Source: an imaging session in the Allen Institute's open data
# One picture in eight shifts the state of the inhibitory network in a patch of visual cortex

A mouse ran on a disc for an hour while eight natural pictures took turns flashing on a screen. For the task, the eight were interchangeable. For the inhibitory neurons in one patch of its primary visual cortex, they were not. When one particular picture was repeating, the upper inhibitory cells climbed over several seconds to more than twice their usual calcium signal, and stayed there through the grey pauses between flashes. Three quarters of them were more active with this picture than with any other.

Yet the cells driven by each flash gave this picture their weakest response, and the pattern it produced resembled the one seen in the 20 s after the pictures stopped altogether. One guess is that the cells' shared favourite is the picture that does least to hold them down.

## The circuit and the experiment

Other work divides cortical inhibitory neurons into a few families. Parvalbumin (PV) cells inhibit the bodies of excitatory neurons, and somatostatin (SST) cells inhibit their dendrites. VIP cells, common in the upper layers, mainly inhibit SST cells and are inhibited by them in return. Layer 1 holds further types, including Lamp5 and Sncg cells. Because these families suppress one another, taking input away from one can raise the activity of another.

In this male mouse, inhibitory neurons of all families made the calcium indicator jGCaMP8s. Eight planes, each 400 µm wide, were imaged about 11 times a second at depths from 40 to 314 µm, from layer 1 to roughly the bottom of layer 3. They yielded 499 stable cell bodies. "Upper cells" here means the 260 at 40 to 154 µm. Activity is given as ΔF/F, the percentage by which fluorescence exceeds its baseline, and differences are in points on that scale. The cells carry no family labels, so every family assignment below is a guess.

The mouse was still in training on a change-detection task. A picture appeared for 250 ms every 750 ms, repeated in a series of typically 14 flashes, and then gave way to another. Licking after a change earned water. No flashes were omitted. For 44 minutes the mouse caught 86% of changes, while also licking at 15% of repeats. It then lost interest and caught only 25%. It ran about 70% of the time. While engaged it braked at the flashes, from 34 to 24 cm/s on average, a habit that nearly vanished late in the hour.

## One picture lifts most of the network

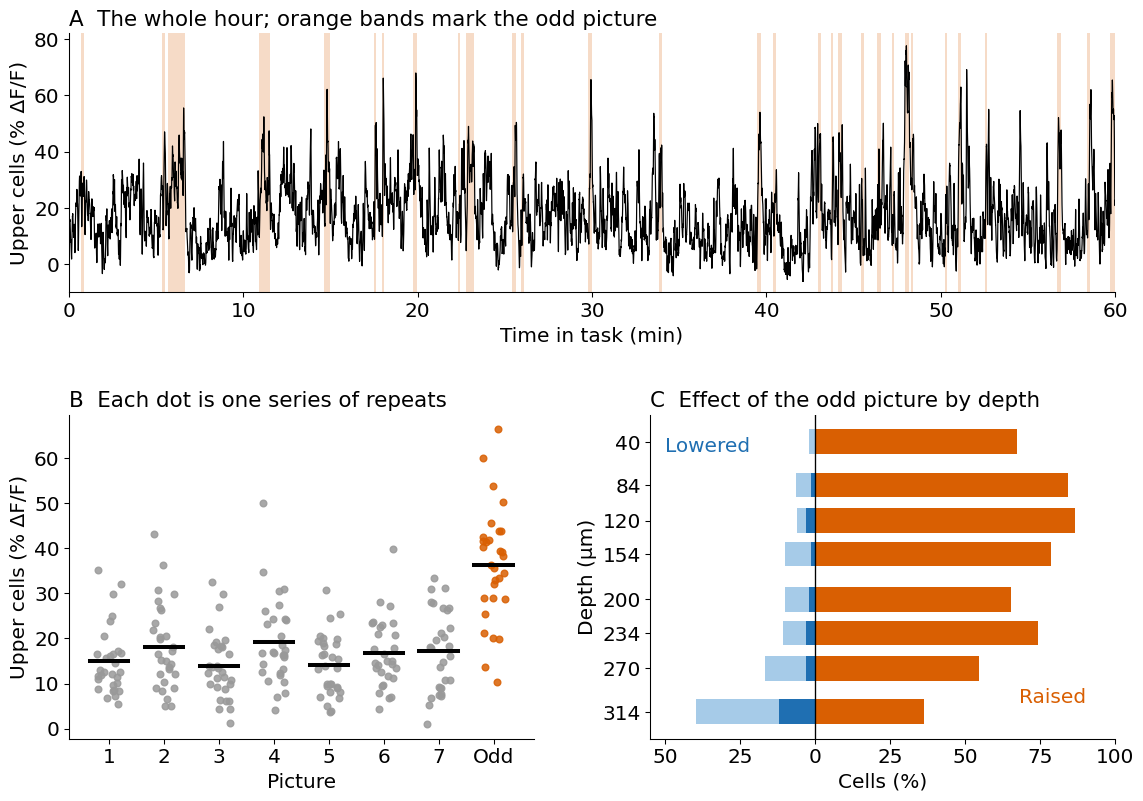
Call it the odd picture (number 62 in the Allen image set). Once a series was under way, and away from licking, the upper cells averaged 36% ΔF/F with the odd picture and 14 to 19% with each of the other seven. Of the 260 upper cells, 195 were most active with it. Shuffling the picture labels among series rarely gave so much agreement (p < 0.01). The elevation was as plain at the end of the grey gap, 37% against 15%, as during the flash.

Across all depths, 347 cells (70%) were significantly raised after allowing for running, licking and time in the session. The share peaked at 84 to 87% in the planes at 84 and 120 µm and fell to 36% at 314 µm.

Running does not explain this. At matched speeds of 20 to 35 cm/s the upper cells stood at 43% against 18%. With the mouse standing still they stood at 17% against 7%, although only six odd series offered such moments. Picture and running thus seem to multiply. The effect was similar in each third of the hour. The neuropil, the mesh of labelled fibres around the cells, brightened too, but 279 of the 347 cell bodies brightened proportionally more than their surroundings.

The mouse's choices showed no trace of all this. It caught 66% of changes to the odd picture, 69% of changes away from it and 64% of the rest. It licked in error no more often during it. This argues against a general alarm or a special meaning, and for a cause in what the picture delivers to this patch of cortex. Arousal cannot be excluded, since pupil size was not available.

## A minority falls at once, and the majority rises slowly

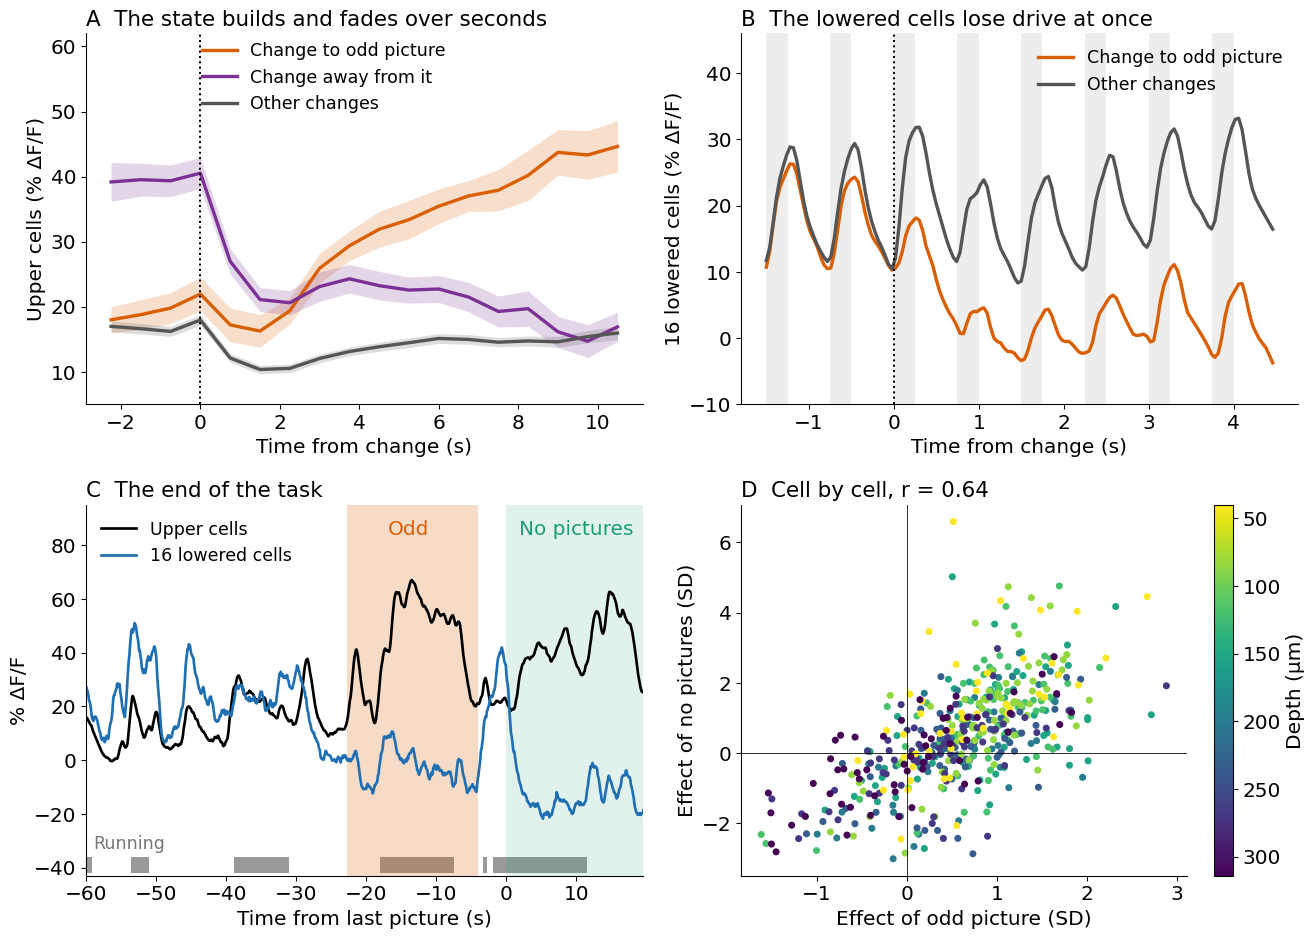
Some cells went the other way. Sixty-three were lowered by the odd picture, but subtracting a brightening neuropil can fake such a fall. Sixteen dimmed clearly even in uncorrected fluorescence (dark blue in the first figure). Seven of these lay in the deepest plane and none in the shallowest. They responded well to the other pictures, and they lost their drive immediately. The first flash of the odd picture raised them by 8 points, against 21 for the first flash of other pictures.

The upper cells hardly distinguished that first flash. Their excess over other series was 4 points, about what it had been before the change. It grew to 14 points after 3 s and levelled off at 29 points after 9 s. When the odd picture was replaced, the excess halved in 1.5 s and then left a tail that lasted about 9 s.

Part of this slowness is calcium accumulating, and part is the mouse pausing to drink after a change. Firing estimated from the calcium signal reached most of its final level within about 3 s. The rise also followed the ten changes that the mouse ignored, and there it was under way within 1.5 s. The order of events suggests that the picture first fails to excite one group of cells, and that a much larger group then drifts upward.

## The odd picture partly mimics an empty screen

Imaging continued for 20 s after the last flash, with the screen presumably grey, which gave a single unplanned test. The 16 lowered cells dropped, and the upper cells climbed to 45% ΔF/F, against 21% during running with ordinary pictures in the preceding minutes. Cell by cell, the effect of having no pictures matched the effect of the odd picture, with a correlation of 0.64. The match held within every plane (0.48 to 0.76). For each ordinary picture, compared with the other six, it lay within 0.2 of zero. No equally long stretch of ordinary pictures resembled the odd picture at much above 0.4. An odd series had ended shortly before, but stretches at the same delay after other odd series reached at most 0.22.

Other work offers a mechanism. VIP cells in this area prefer low contrast and are suppressed by high contrast, while SST cells prefer high contrast (Millman et al., 2020, eLife). My guess is that the odd picture presents little contrast to the part of the visual field this patch serves. SST-like cells would then go undriven and release VIP and layer 1 cells. The picture itself was not available to check. If the guess is right, patches serving other parts of the visual field should have other odd pictures, or none.

Three observations limit this reading. The 20 s before the task matched much less well, at 0.26, no better than some stretches of ordinary pictures. The 16 cells were low then, but the baseline at the start of imaging is too uncertain to tell whether the upper cells were raised. Second, the odd picture was not simply invisible, because many cells still followed its flashes. Third, the two groups were no simple seesaw. Across the seven ordinary pictures they did not move in opposition. Their leftover flash-to-flash fluctuations correlated at only −0.13, and at +0.29 without neuropil correction. The 16 cells may report the missing drive without being the ones that do the suppressing.

## Two sets of cells take turns within each flash cycle

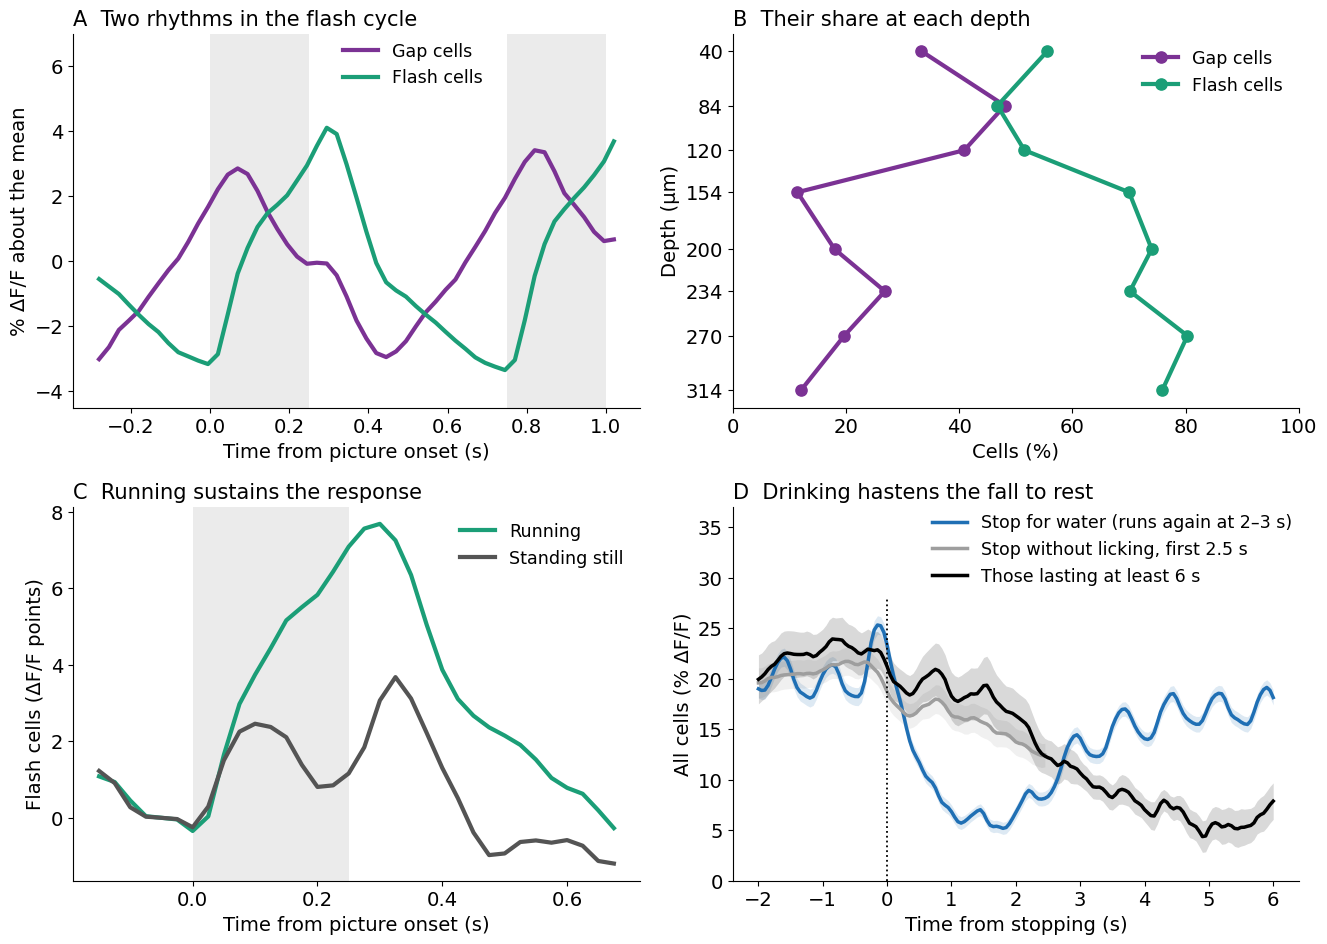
With the ordinary pictures, 137 cells (27%) grew more active during the second half of the grey gap, 106 of them even in uncorrected fluorescence. These "gap cells" began rising about 300 ms before the next picture, peaked about 60 ms after it appeared, and then fell. Another 307 (62%), the "flash cells", started rising 30 to 50 ms after picture onset and peaked at about 300 ms. Each cell's behaviour in the gap was stable, correlating at 0.95 between alternate series.

Gap cells made up 42% of the cells in the top three planes and 18% below. Their ramp was at least three times larger during running than at rest. It did not come from the mouse's rhythmic braking, for it was fully present when speed stayed steady.

This division, made without the odd picture, predicts the response to it. The odd picture raised 88% of gap cells and 59% of flash cells, and 15 of the 16 lowered cells were flash cells. It also gave flash cells their smallest flash response, 4.0 points against 5.2 to 8.3 for the other pictures. Weak drive is not the whole explanation, though. The two next-weakest pictures left the upper cells at their lowest, and gap cells dipped as far after odd flashes as after others.

VIP cells are known to ramp between familiar pictures in this task and to be suppressed at picture onset (Garrett et al., 2020, eLife). Many gap cells are probably VIP cells, and the flash cells probably include PV and SST cells. The ramp is thus already present during training. It need not signal expectation. Cells recovering from each flash's suppression would look the same, and a fixed rhythm cannot separate the two accounts.

## Running prolongs the response, and a change amplifies it

When the mouse stood completely still, the flash cells' average response had two brief peaks, one after the picture appeared and one after it vanished, with a sag between. When it ran, the sag disappeared and activity climbed throughout the picture. Running multiplied the early response, at 50 to 150 ms, by 1.5. It multiplied the late response, at 200 to 350 ms, by 3.5, from 2.0 to 7.2 points, or by about 2.6 if slight movements count as rest. The late gain held for all eight pictures and in 93% of flash cells. It also held within the 45 series that contained both running and rest, so slow drift is not the cause.

Electrical recordings have shown a similar shift from transient to sustained firing in visual cortex during locomotion (Horrocks et al., 2024, Nature Communications). Here it appears in the inhibitory cells, probably because they pool a longer-lasting excitatory drive.

A change of picture nearly doubled both parts of the response. Across all cells the early part rose from 2.8 to 5.3 points and the late part from 3.7 to 6.8. Ninety-nine cells showed a significant early increase and none a decrease. The early response was 5.6 points when the mouse caught the change and 4.9 when it missed. With picture, running, prior activity and time accounted for, the difference was −0.4 ± 0.5 points. Repeats that drew a mistaken lick showed no boost. The cells therefore registered the change on the screen whatever the mouse decided, most simply because a new picture recruits inputs that have not yet adapted.

## Stopping to drink quickly quiets nearly every cell

Between 1 and 2.5 s after a rewarded change, 445 cells (89%) fell significantly below their prior level and only 10 rose. Some fall is expected, since the mouse stopped to drink and 80% of cells increased their activity with running.

Ordinary stops acted more slowly, however. From the same starting activity and nearly the same speed, 109 stops for water lowered the population by 13.5 points over this interval, while 54 stops without licking lowered it by 5.9. The difference persisted when both kinds came from the later part of the session. Stops with unrewarded licking lowered it by only 6.1 points, but they held one or two licks against about 15, so water and sustained licking cannot be told apart.

Drinking hastened the fall without deepening it. In 21 lick-free stops that lasted at least 6 s, the cells reached the same floor, about 6% ΔF/F, but took four to five seconds instead of one. On 19 occasions when the mouse was already still, and activity already low, reward caused no further fall. A plausible account is that drinking abruptly ends an alert, watchful state that otherwise outlasts running by several seconds. This contrasts with the widespread activation of VIP cells by reward reported during learning of an auditory task (Szadai et al., 2022, eLife). No comparable surge appeared here, although a brief one could hide under the change response.

## A few layer 1 cells fall almost silent when the task begins

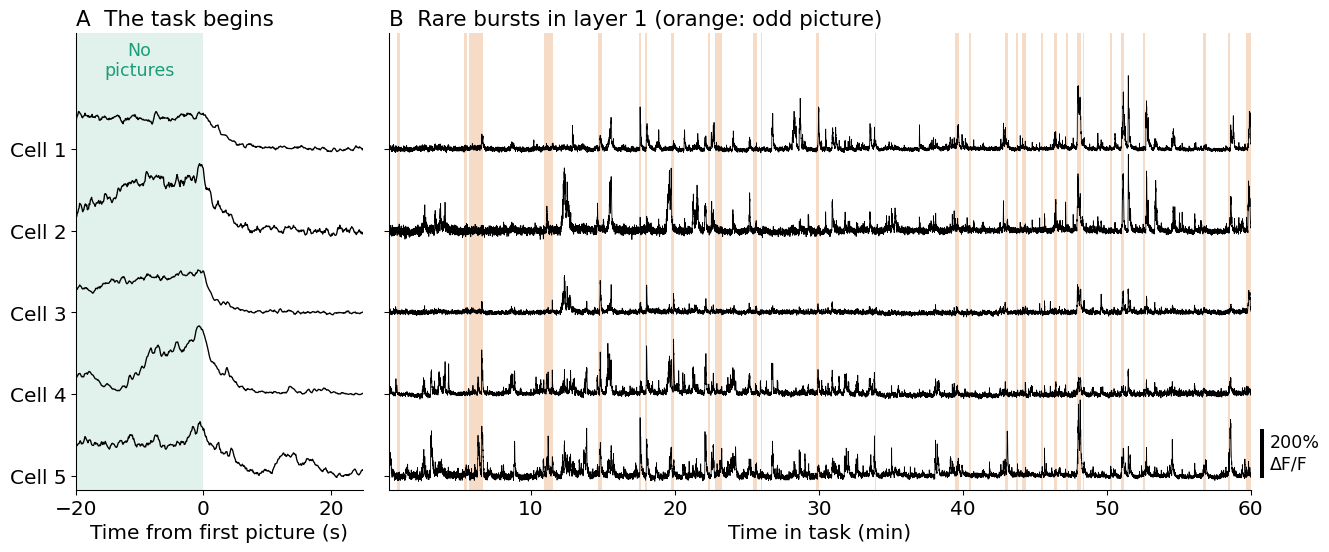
Most cells were far from sparse. Their signals wandered continuously, with a median skewness of only 0.6, where high values mean rare large events. Eleven cells exceeded 2.5, and all lay at the top of the cortex: eight at 40 µm and three at 84 µm. Each produced just 13 to 32 large bursts in the hour. A typical burst reached 160% ΔF/F and lasted 2.7 s at half height. About 70% of bursts came within 2 s of one in another of these cells, against 18% by chance. The odd picture filled 12% of the time but held 34% of the bursts.

In five of the cells at 40 µm, shown above, this sparseness depended on the situation. Before the first picture they averaged 138 to 204% ΔF/F, far above the other sparse cells. Within about six seconds of the first flash they had collapsed, and over the task they averaged 4 to 15%. Removing the pictures did not simply restore them. Four of the five stayed at their task level for 11 s after the last flash, and then all five burst together as the mouse stopped running.

These cells can sustain high activity. The stream of pictures may keep them from doing so, but their shared bursts and late return suggest that the animal's state matters too. Sncg cells are candidates, since they are almost uniformly suppressed by visual stimuli (Bugeon et al., 2022, Nature), but some Lamp5 and VIP cells are suppressed too.

## Depth matters more than sideways distance

One shared fluctuation spanned the whole patch and carried about a fifth of the variation left after picture and behaviour were accounted for. Cells in neighbouring planes correlated at 0.21 when within 75 µm of each other sideways, and still at 0.18 when more than 250 µm apart. Across 200 µm or more of depth the figure was 0.14. Similarity of picture preference, the correlation between two cells' mean activity across the eight pictures, slipped only from 0.35 to 0.29 over more than 300 µm sideways, but fell to 0.11 across that depth. This contrast came largely from the odd picture. Without it, similarity fell from 0.19 to 0.11 sideways and to 0.06 in depth. This fits a network whose mix of cell families changes with depth while its inputs spread widely within a layer.

Shared activity did not erase detail. Eighteen cells strongly favoured one of the ordinary pictures. The sharpest, at 84 µm, averaged 44% ΔF/F for its favourite and at most 12% for the rest. The population identified the current picture in 99% of held-out repeats, against 12.5% by chance, even at the end of the grey gap. Lingering calcium could carry that information, so it is no evidence of memory.

## What this session adds

In this one patch of one mouse, the inhibitory network had no single resting level between flashes. Several seconds of one particular picture roughly doubled that level in the upper cells, about as running did. Averaging over pictures, or measuring each flash against the moment before it, would hide this. Whether the excitatory neurons end up more inhibited or less remains open. They were not recorded, and the answer depends on how many of the raised cells inhibit other inhibitory cells.

